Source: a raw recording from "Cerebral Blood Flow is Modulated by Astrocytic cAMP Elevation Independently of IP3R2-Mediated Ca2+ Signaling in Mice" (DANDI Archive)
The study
The authors ask whether a rise in astrocyte cAMP changes the diameter of brain blood vessels, and whether this needs calcium release through IP3R2. Other recordings use a blue-light-activated cyclase (bPAC) in mouse cortical astrocytes; control mice, IP3R2 knockouts, startle and whisker stimulation serve as comparisons.

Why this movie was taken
It is one of several startle-session recordings from different mice, not chosen for what it shows, so it may be uneventful. Awake female, 11 weeks, strain Mlc1-PinkFlamindo; one-photon macroscope view of the cortex from above, spanning both hemispheres. Pink Flamindo in astrocytes brightens as cAMP rises; vessels are dark and single cells are not resolved. Left: fluorescence, fixed contrast, gamma 0.7. Right: smoothed change from the first 16 s, black -2.0%, mid-grey none, white +2.0%. Blood volume, movement and bleaching also alter brightness; a fast change along the large venous sinuses may reflect blood volume rather than cAMP. Small sideways shifts were corrected, bleaching was not. The excerpt is raw frames 601-1200 of 7440, four averaged per frame (0.8 s apart), 0 to 119.2 s. Startle times are not stored; one probably falls near 24 s, inferred from other recordings. Scale not recorded; view may be rotated or mirrored.

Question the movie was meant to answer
Does the astrocyte cAMP signal change across the cortex during a startle session, and if so when and where?

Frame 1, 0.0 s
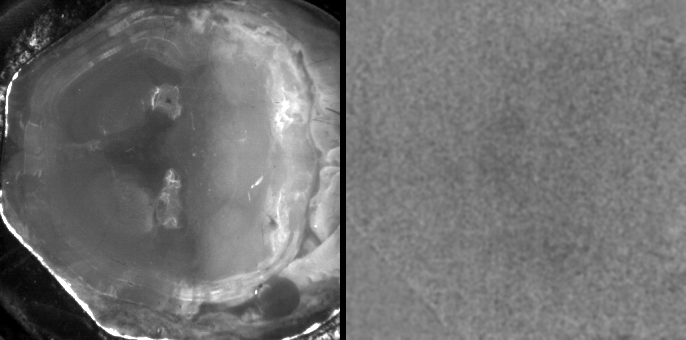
Astrocytes tile the cortex, and their endfeet wrap its vessels, so they sit between neuromodulators and blood flow. In other work, a startle drives locus coeruleus neurons to release noradrenaline widely, and astrocyte alpha-1 receptors raise calcium through Gq and IP3R2, usually within seconds. Beta receptors can drive Gs and adenylyl cyclase, but this arm seems to need longer noradrenaline release: in mouse auditory cortex, abrupt facial air puffs raised astrocyte calcium without a significant cAMP rise, and in parietal cortex noradrenergic axons had to be driven for about 10 s or more before Pink Flamindo brightened (PMC6981284). Here Pink Flamindo reports the cAMP arm as the pooled signal of many astrocytes, and the session asks whether arousal raises it, and whether it does so everywhere or regionally. Vessel diameter cannot be measured at this scale, but blood absorbs light, so dilation could dim the same signal.

At this moment the astrocytes appear to be at resting cAMP: the change map stays close to zero over both hemispheres, with fine noise and only a faint, diffuse dip in places, too weak to separate from small blood-volume fluctuations. This frame belongs to its own reference period, so near-zero change is expected and does not tell us the absolute cAMP level. The stronger resting fluorescence along one side of the cortex likewise cannot be read as higher cAMP, because sensor expression, illumination and the overlying bone or window probably contribute.

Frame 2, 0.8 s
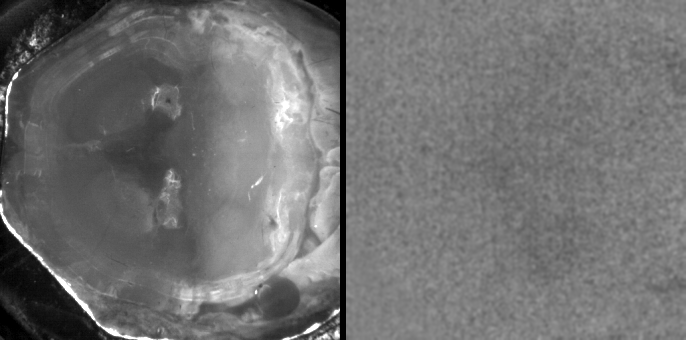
The cortical astrocytes show no resolvable change in cAMP over this 0.8 s. The Pink Flamindo change map stays near its reference level across both hemispheres, and its fine grain reshuffles as noise would. Steady fluorescence does not mean idle chemistry: in astrocytes, as in other cells, adenylyl cyclases keep making cAMP while phosphodiesterases break it down, so a balanced turnover would look flat here.

The faint, diffuse dip over the more strongly fluorescent side of the cortex is still there, so it is probably not pure pixel noise. It remains a small fraction of the ±2% range and barely changes between frames. Slightly more blood absorbing light there than on average over the reference period could explain it, as could slightly lower cAMP, and this signal alone cannot separate the two. Neither frame shows an arousal response, which fits a quiet baseline well before the probable startle.

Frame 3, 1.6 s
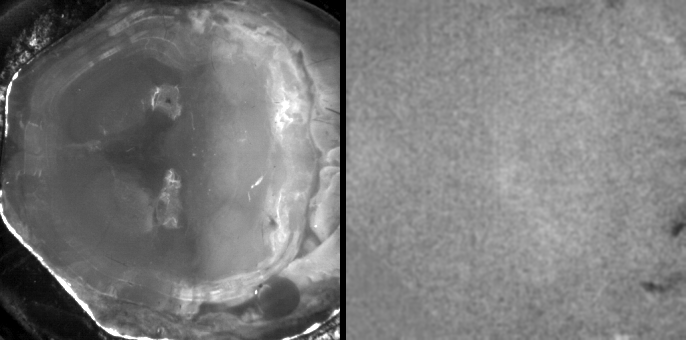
The astrocytes probably have not changed their cAMP here; a fast optical change, most likely from blood or movement, has passed over the cortex. In a single 0.8 s step the Pink Flamindo signal rises by about 0.6% over the more strongly fluorescent tissue and 0.3% over the darker cortex. The rise is clearest near the midline and along a diffuse slanting band through the zone that was faintly dimmed before. The earlier dip is therefore hard to read as low cAMP: it may simply be rest, measured against a 16 s average that includes brighter moments such as this.

Receptor-driven cAMP would have to build up through Gs and adenylyl cyclase, and would be expected to climb over many frames. A small drop in blood volume could instead let more light escape at once, and in other work inert GFP in mouse visual cortex brightened by about 1% when mice began to run, mainly through blood-vessel changes (PMC12119086). New dark patches at the tissue margin suggest that the awake mouse also moved, although the rigid rim shows no shift. Both could occur together, since movement can shift blood volume. Whether the brightening persists will help separate these from cAMP.

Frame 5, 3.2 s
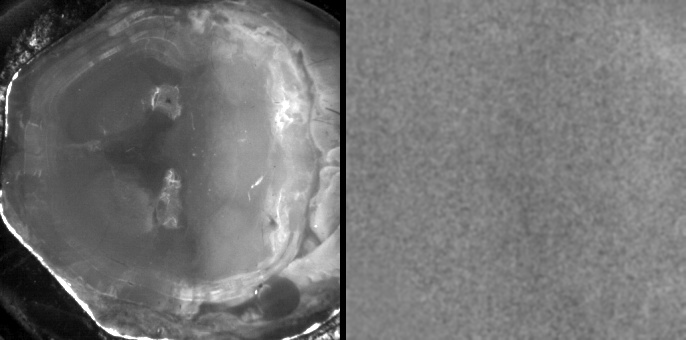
The brightening did not persist: the Pink Flamindo signal stayed slightly raised at 2.4 s, then by 3.2 s fell back to about the reference level or just below it across the central cortex. Astrocytes could not plausibly raise and clear cAMP over this whole area so quickly. Clearing it needs phosphodiesterases to break it down and the sensor to release it, which for receptor-driven signals would be expected to take many seconds.

The dark patches at the tissue margin persisted at 2.4 s and were gone by 3.2 s, in step with the brightening. That shared timing favours a brief movement by the awake mouse, perhaps with a small shift in cortical blood volume, and supports the earlier reading. The slight dimming now, with a faint thin dark line in the central field, could be returning blood or residual displacement, but it is barely above noise. Resting astrocyte cAMP therefore shows no resolvable change, and transients of this size and speed set a floor for judging any later response.

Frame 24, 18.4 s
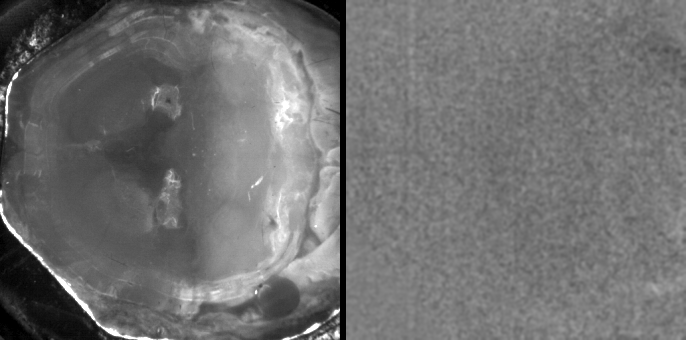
The astrocytes hold their pooled cAMP near the resting level through these 15 s, so no slow response is building ahead of the probable startle. The one clear departure is a second brief brightening: from 9.6 to 11.2 s the Pink Flamindo signal rises by roughly 0.2 to 0.6%, most along two faint arms that meet near the midline, less over the darker cortex, and is gone by 12.0 s. Its vessel-like course and speed favour a brief drop in blood in large veins over cAMP. Small dark patches at the tissue margin come and go with it, as in the first transient, so the mouse probably moved again, although the rigid rim stays still.

In other work, spontaneous movement often accompanies locus coeruleus activity, yet neither transient here is followed by a sustained rise. Any noradrenaline released was probably too little to raise pooled cAMP detectably. Between the transients and by 18.4 s the tissue sits about 0.1 to 0.2% below reference, as it did in the first frames. That is probably its true resting level, because the reference period includes both brightenings.

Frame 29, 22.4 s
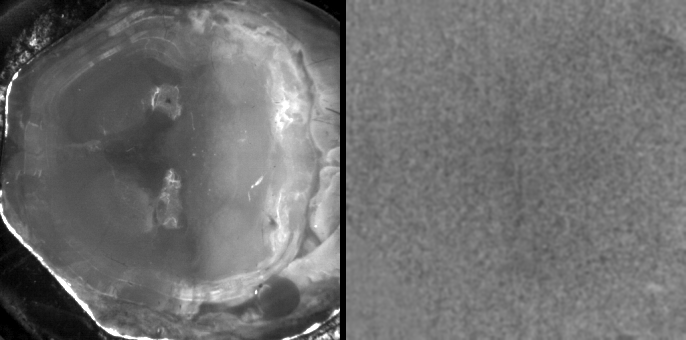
The astrocytes still show no rise in cAMP, so they approach the probable startle near 24 s from a quiet baseline. The Pink Flamindo signal sinks slowly instead of climbing. The darker cortex falls from about 0.1% to just under 0.2% below its reference level by 22.4 s, and the midline tissue between the later-noted dim zones falls from about 0.2 to 0.3% below.

This dimming is small but grows steadily and is largest in the central field. Venous blood slowly accumulating there could absorb more light; bleaching alone would not readily favour that zone. A modest fall in cAMP cannot be excluded. Within it, a faint, thin dark line like the one seen at 3.2 s appears weakly at 20.0 s, is hard to find at 20.8 s and is slightly clearer at 21.6 and 22.4 s. A fall in astrocyte cAMP would not be expected to draw so thin a line or to flicker within a second, so slightly more blood in a vessel, or image noise, is more likely. Any startle response should be judged against this slightly lowered level.

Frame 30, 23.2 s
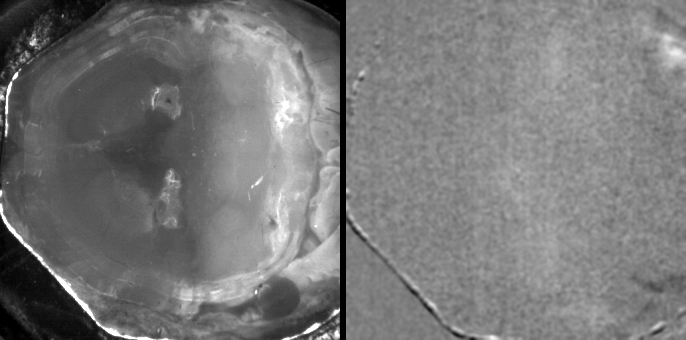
The mouse has most likely just moved abruptly, and the cortex brightens with that movement too fast to be a cAMP response. Within 0.8 s, paired dark and light edges appear along the rigid rim of the preparation, as residual displacement would produce, and a strong bright patch appears in tissue beyond the cortical margin. No rim edges were noted in the two earlier transients, so this movement was probably larger. It falls close enough to the inferred 24 s to be the startle reflex itself, whose brainstem circuit acts within tens of milliseconds, but a spontaneous movement remains possible.

Over the cortex, Pink Flamindo fluorescence rises by a fraction of a percent, most clearly in a diffuse band through the central cortex that was slightly dimmed before. Displacement, or less blood absorbing light there, could do this at once. If noradrenaline has been released, astrocyte beta receptors would only be starting to engage cyclase, so a cAMP response should outlast the movement.

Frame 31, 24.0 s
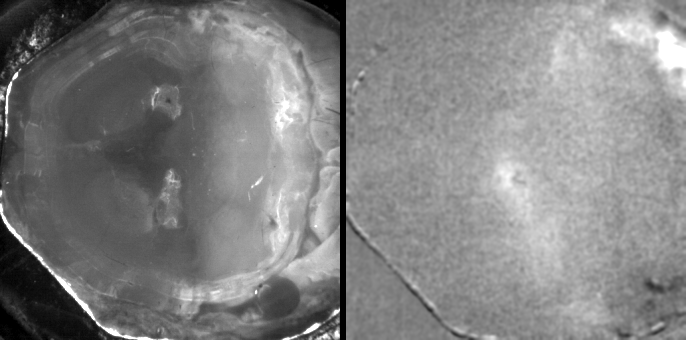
The mouse is probably still moving or braced, and blood has probably shifted out of large surface veins, while the astrocytes have had too little time to raise cAMP much. The tissue beyond the cortical margin now brightens past the +2% limit and the rim edges remain, so the movement has lasted across two frames.

Over the brain, the Pink Flamindo signal rises unevenly. It is strongest at a small focus near the apparent midline and along a band slanting away from it, with a weaker streak on the opposite side. This bent course at the border of the more strongly fluorescent tissue suggests that it follows the transverse sinuses, which in the mouse run where the occipital lobe meets the cerebellum (PMC4466257). Less blood absorbing light there could brighten it at once. The dark notch within the focus coincides with a bright, opaque patch lying over the brain, which probably masks the change beneath it. The rise is not confined to the band: the more strongly fluorescent tissue is already up by nearly 1% and the darker cortex by about 0.5% from just before the movement. A noradrenaline-driven cAMP response should outlast the vessel-like brightening.

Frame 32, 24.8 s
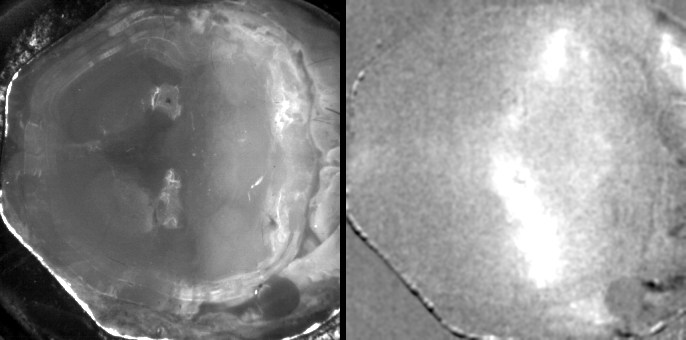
Blood has most likely drained quickly from the transverse sinuses, the large dural veins crossing behind the cortex, so less light is absorbed there. Within 0.8 s, the weak slanting band brightens past the +2% limit, and the streak on the opposite side strengthens into a patch joined faintly to the midline focus. This bent, two-sided course strengthens the sinus reading.

Displacement alone fits poorly, because the rim edges are no stronger than a frame earlier while the band grows severalfold against its surroundings. A startled mouse's abrupt breath or muscle bracing could alter venous pressure, and arterial constriction could reduce inflow, but neither is measured here.

The Pink Flamindo signal also jumps across the rest of the brain, to about 1.4% above reference in the more strongly fluorescent tissue and 0.5% over the darker cortex. So broad a rise in about two seconds is most simply lower blood volume in smaller vessels too, perhaps with some movement. An early cAMP contribution is possible but would be hard to see beneath it. A rise that outlasts the sinus brightening would favour astrocyte cAMP.

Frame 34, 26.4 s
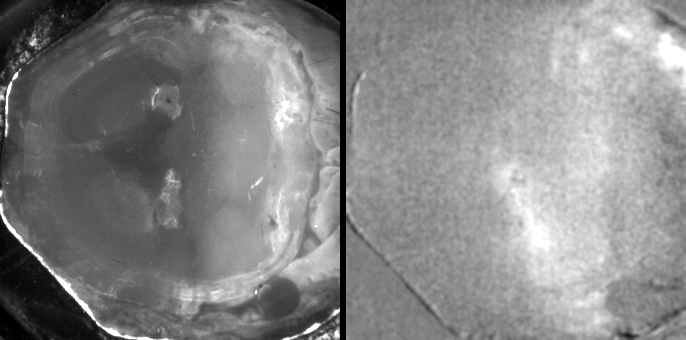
Blood has most likely begun refilling the transverse sinuses. One slanting arm stays near the +2% limit at 25.6 s and fades to a thin core by 26.4 s, while the opposite arm loses its contrast sooner and by 26.4 s hardly stands out from its surroundings. The two sides therefore refill at different rates, as paired outflow channels can. Astrocytes could hardly clear a cAMP rise this large in under two seconds.

The rim edges weaken, so most of the movement is over, although tissue beyond the margin stays bright. The rest of the brain has not yet settled: the more strongly fluorescent tissue is still about 1.2% above reference, down from 1.4%, and the darker cortex is still about 0.3% above, down from just over 0.5%. Both are falling slowly behind the sinuses, which fits small vessels refilling after the large veins. A cAMP response could be hidden beneath this, but only renewed growth after the fall would favour it.

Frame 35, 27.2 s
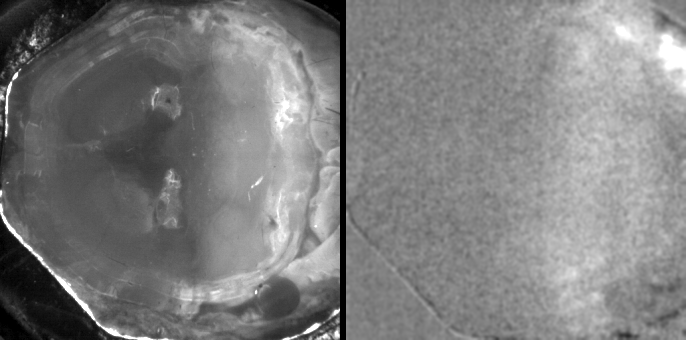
The large sinuses have probably refilled, while the more strongly fluorescent tissue lags behind them. The thin bright core at 26.4 s disappears within 0.8 s, together with the midline focus, and one arm is now slightly darker than the tissue beside it. This brightening appeared and vanished within about 4 s, which fits a venous pressure swing far better than astrocyte cAMP, whose clearance would be expected to be slower and less confined to a vessel-like path.

The Pink Flamindo signal remains about 0.8% above reference across the brighter tissue, on both sides of the apparent midline, but it was 1.2% one frame earlier, so it is falling fast. The darker cortex has dropped back close to its reference level in the same step. A rise that decays this quickly, in step with the rest of the brain, is more likely blood returning to small vessels than a noradrenaline-driven cAMP increase. Tissue beyond the margin is still strongly bright, so some lasting displacement there is also likely.

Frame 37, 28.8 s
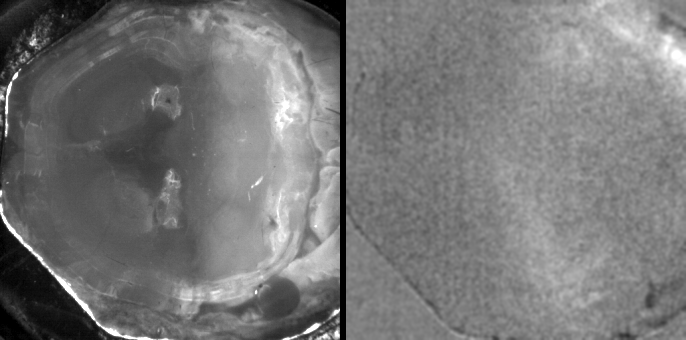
The early rise that might have been astrocyte cAMP is now fading instead of growing, so blood or movement becomes its likelier cause. Over the more strongly fluorescent tissue, Pink Flamindo is still slightly raised at 28.0 s, but by 28.8 s most of that area is back near its reference level. A noradrenaline-driven cAMP signal would be expected to keep building this soon after a startle. Refilling small vessels or tissue settling back after the movement could reverse within these two frames.

The bright tissue beyond the margin shrinks at the same time. The rim edge changes from light to dark, so the preparation probably still shifts slightly. What remains is a faint slanting band, mainly on one side of the midline, close to the earlier sinus brightening. It probably reflects slightly reduced venous blood or residual displacement. A slower cAMP response over the coming tens of seconds is not excluded.

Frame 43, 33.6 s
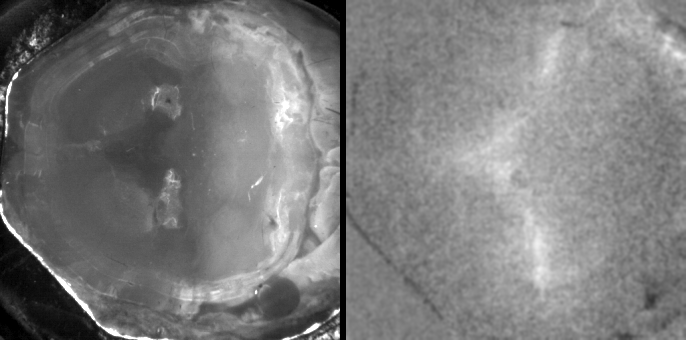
The dural sinuses are probably losing absorbing blood again, but this time slowly, over about 4 s, and without a new burst of rim movement. The faint band sharpens into one transverse sinus by 30.4 s. The opposite arm becomes clear by 32.0 s, and the two meet at an angle near the apparent midline, like the sinus confluence. A weak spur from there runs toward what may be the sagittal sinus. This shape argues against residual displacement; the small dark notch marks an opaque patch on the surface.

Noradrenaline can constrict arteries and so reduce venous outflow, which could follow a startle with this delay. Changed breathing, venous pressure or blood oxygenation are alternatives. Astrocyte endfeet do not sheathe dural sinuses, so this vessel-shaped rise is poor evidence for cAMP.

The tissue around them has also turned upward. Behind the sinuses Pink Flamindo climbs from near reference at 30.4 s to almost 0.4% above it at 33.6 s, and the darker cortex from just below reference to about 0.2% above, so a diffuse rise began about 7 s after the probable startle. Smaller vessels losing blood would look like this; if astrocyte cAMP is rising, the diffuse signal should outlast the sinus brightening.

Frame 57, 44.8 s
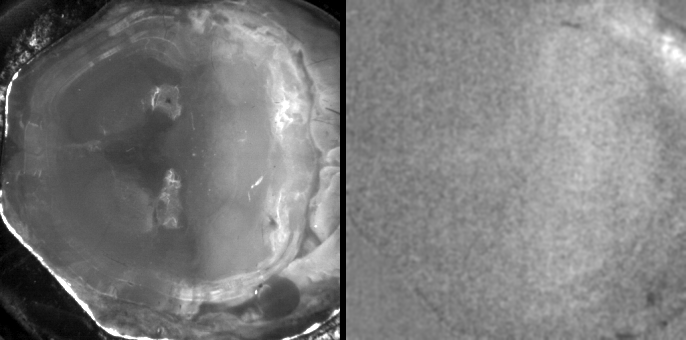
The sinuses have largely refilled, while a broader signal has outlasted them. The V-shaped brightening peaks between 34 and 37 s, then its arms sink into the surrounding tissue by about 44.8 s; a faint excess remains at the confluence and along the spur toward the sagittal sinus.

Behind the sinuses, Pink Flamindo keeps climbing without a break while they fade: it reaches about 0.9% above reference at 41.6 s, some 18 s after the probable startle, and has eased to 0.75% by 44.8 s. The darker cortex rises with it to about 0.3% near 38 to 39 s and still holds just over 0.1%, which is 0.2% above its level before the startle. A slow, diffuse course like this fits noradrenaline-driven cAMP in astrocytes. Lower tissue blood volume lagging the sinus event remains an alternative, since the climb began alongside the sinus brightening.

If the V marks the transverse sinuses, much of the brighter tissue lies behind the cortex, probably midbrain or cerebellum, where Bergmann glia could contribute. Persistence would favour cAMP.

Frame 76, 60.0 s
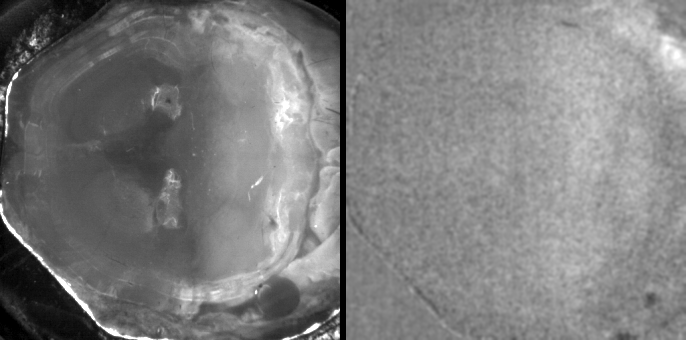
The astrocytes probably hold a slightly raised cAMP level, now some 36 s after the probable startle. Behind the sinuses the diffuse Pink Flamindo rise spans both sides of the midline and stays between about 0.6 and 0.75% above reference through these 15 s, without clear growth. Neither transverse sinus reappears as a band, so the plateau has separated from the fast venous events.

Sustained beta-receptor and Gs signalling, with cyclase output balancing phosphodiesterase breakdown, could hold such a plateau. In other work, Pink Flamindo responses to 30 s of noradrenergic-axon stimulation lasted about 38 s (PMC6981284). The case is still not secure: inert GFP in mouse cortex can brighten by about 1% from blood-vessel changes alone (PMC12119086), so lower blood volume could contribute.

The darker cortex is also raised, by about 0.2% above reference and nearly 0.3% above its level before the startle, while areas outside the tissue stay flat. Its smaller rise is partly dilution, because the darkest surroundings already read about 80% as bright as this cortex. If that background is removed, the plateau is roughly 2.5% behind the sinuses and 1.2 to 1.6% over the darker cortex, with no step at the border. The response therefore looks graded, not absent in front.

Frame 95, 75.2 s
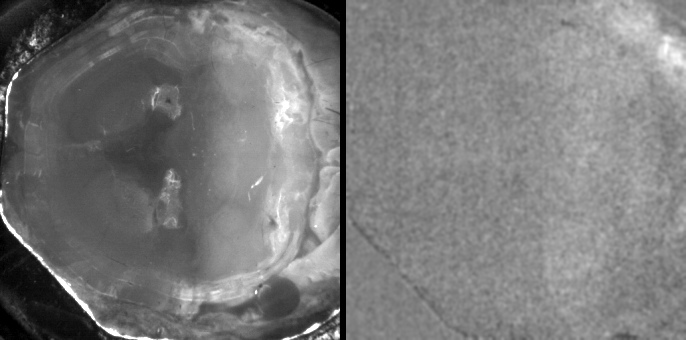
The plateau is now giving way: the astrocytes are probably letting a small cAMP rise subside, about 40 to 50 s after the probable startle. Behind the sinuses Pink Flamindo is still 0.8% above reference at 62.4 s, drops to 0.5% within about 5 s, then holds near there until 74.4 s, so more than half of the rise remains at 75.2 s. A fall over seconds to tens of seconds fits phosphodiesterases outpacing cyclase as noradrenaline is cleared or beta receptors desensitise, but the stepped course could also mean that part of the signal was blood volume returning.

Tissue beyond the margin stays strongly bright while the brain signal fades, so a shared change in posture is a less convincing cause of the earlier plateau. The darker cortex eases too, to about 0.1% above reference, still some 0.2% above its level before the startle.

The raw rise appears to end along a nearly straight line at the border of the strongly fluorescent tissue. Sensor signal diluted by background across that border, or uneven illumination, probably shapes its apparent extent more than astrocyte biology, because the relative rise is continuous across the line once background is allowed for.

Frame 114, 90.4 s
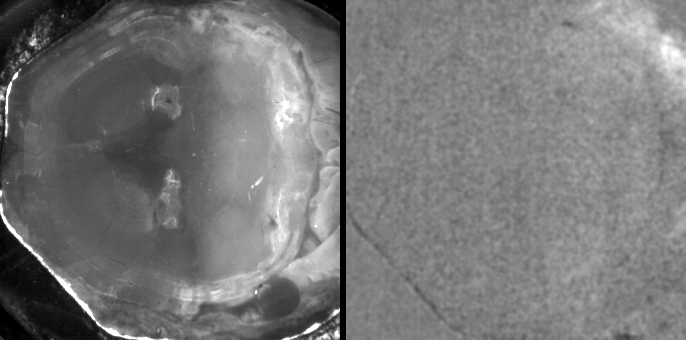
The small rise that may have been astrocyte cAMP is fading unevenly. Behind the sinuses, Pink Flamindo dips to about 0.3% above reference at 80 s, recovers to 0.5% at 84.8 s and falls to just over 0.2% by 90.4 s, about 66 s after the probable startle. That wave is clearly larger than the frame-to-frame flicker and is weak over the darker cortex. Slow small-vessel blood fluctuations could produce it, as could a brief renewal of noradrenaline release, and nothing here separates them. The overall loss over tens of seconds fits phosphodiesterases returning cAMP toward rest, but slow refilling of small vessels would look similar.

The darker cortex has also come down close to its reference level, which is still about 0.1% above where it lay before the startle, and areas outside the tissue stay steady. Neither region is therefore fully back at rest, and bleaching cannot have produced the remaining excess. The sinuses stay quiet. Tissue beyond the margin remains strongly bright, which further separates its lasting change from the fading brain signal.

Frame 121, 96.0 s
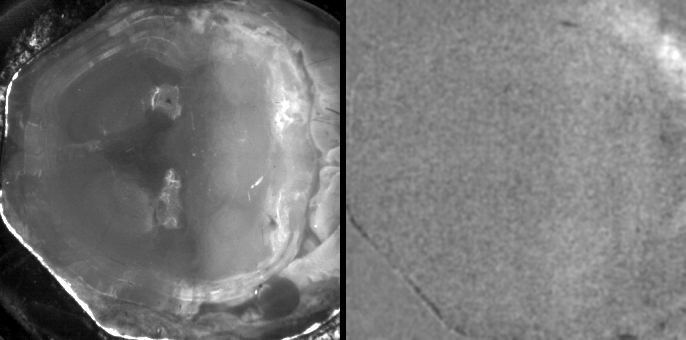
The tissue behind the sinuses has stopped settling. Its Pink Flamindo signal bottoms out just under 0.2% above reference from 91.2 to 92.8 s, which is still about 0.3% above its level before the startle, then climbs again to 0.3% by 96.0 s while the sinuses stay quiet. This lift is no larger than the earlier wavering, so it is not yet evidence of renewed noradrenaline release or cyclase activity. Slow fluctuations in small-vessel blood volume, which occur in awake cortex at rest, could produce it.

The lift again looks strongest up to the nearly straight border of the strongly fluorescent tissue, while the darker cortex stays close to reference. Whatever drives it, that edge probably marks where sensor light is collected well, not a boundary in astrocyte signalling. Persistence over the next 10 s or more would make a second cAMP rise more plausible.

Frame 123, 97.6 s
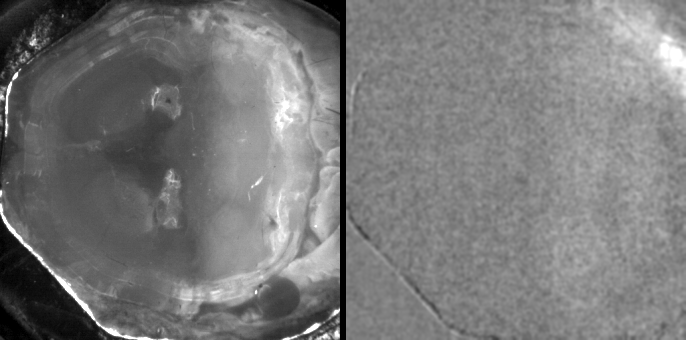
The mouse has probably made another brief movement, and the cortex brightens with it too fast for astrocyte cAMP to be the cause. At 96.8 s, Pink Flamindo fluorescence rises by a fraction of a percent across the tissue behind the sinuses and into the adjoining darker cortex, while the rim of the preparation gains paired light and dark edges. By 97.6 s both have largely subsided. A momentary drop in blood volume or a small displacement could do this; phosphodiesterases would not be expected to clear a cAMP rise this broad in under a second.

Unlike the event near 24 s, neither sinus stands out as a sharp band, so any venous pressure change was probably smaller. The rise also crosses the nearly straight border, so that edge does not hide every optical change in the darker cortex.

A faint lift remains behind the sinuses, patchier on one side of the midline. It resembles the lift before the movement, so renewed cAMP signalling is still unproven.

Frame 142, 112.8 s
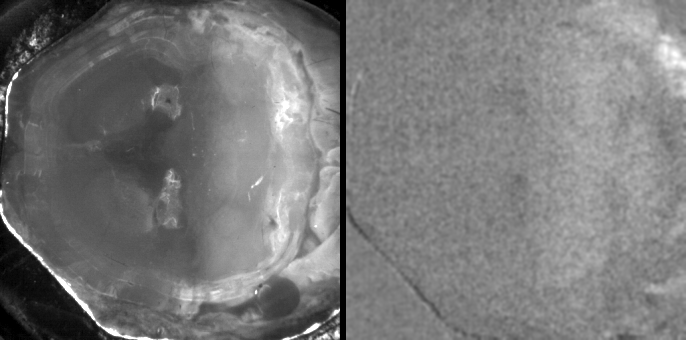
The tissue behind the sinuses has regained a small, diffuse Pink Flamindo rise, making a second astrocyte cAMP increase more plausible, though still unproven. The lift weakened to 0.2% above reference at 100.0 s, regrew to 0.5% by about 105 s, and holds there through 112.8 s on both sides of the midline.

Its start looks partly venous. Between about 103 and 108 s the confluence and both arms of the V brighten weakly again, and the darker cortex rises with them by about 0.25% before returning close to reference by 112.8 s. That short, broader component repeats the sinus brightening of 30 to 40 s on a smaller scale, so lower blood volume is its likelier cause. What remains behind the sinuses after the V fades is the better candidate for cAMP.

This sequence follows the brief movement at 96.8 s by several seconds, as the larger one followed the probable startle. Arousal accompanying the movement could have released noradrenaline, constricted vessels and engaged beta receptors and cyclase. However, the lift at 94.4 s came before that movement, and slow small-vessel blood fluctuations could produce the same pattern.

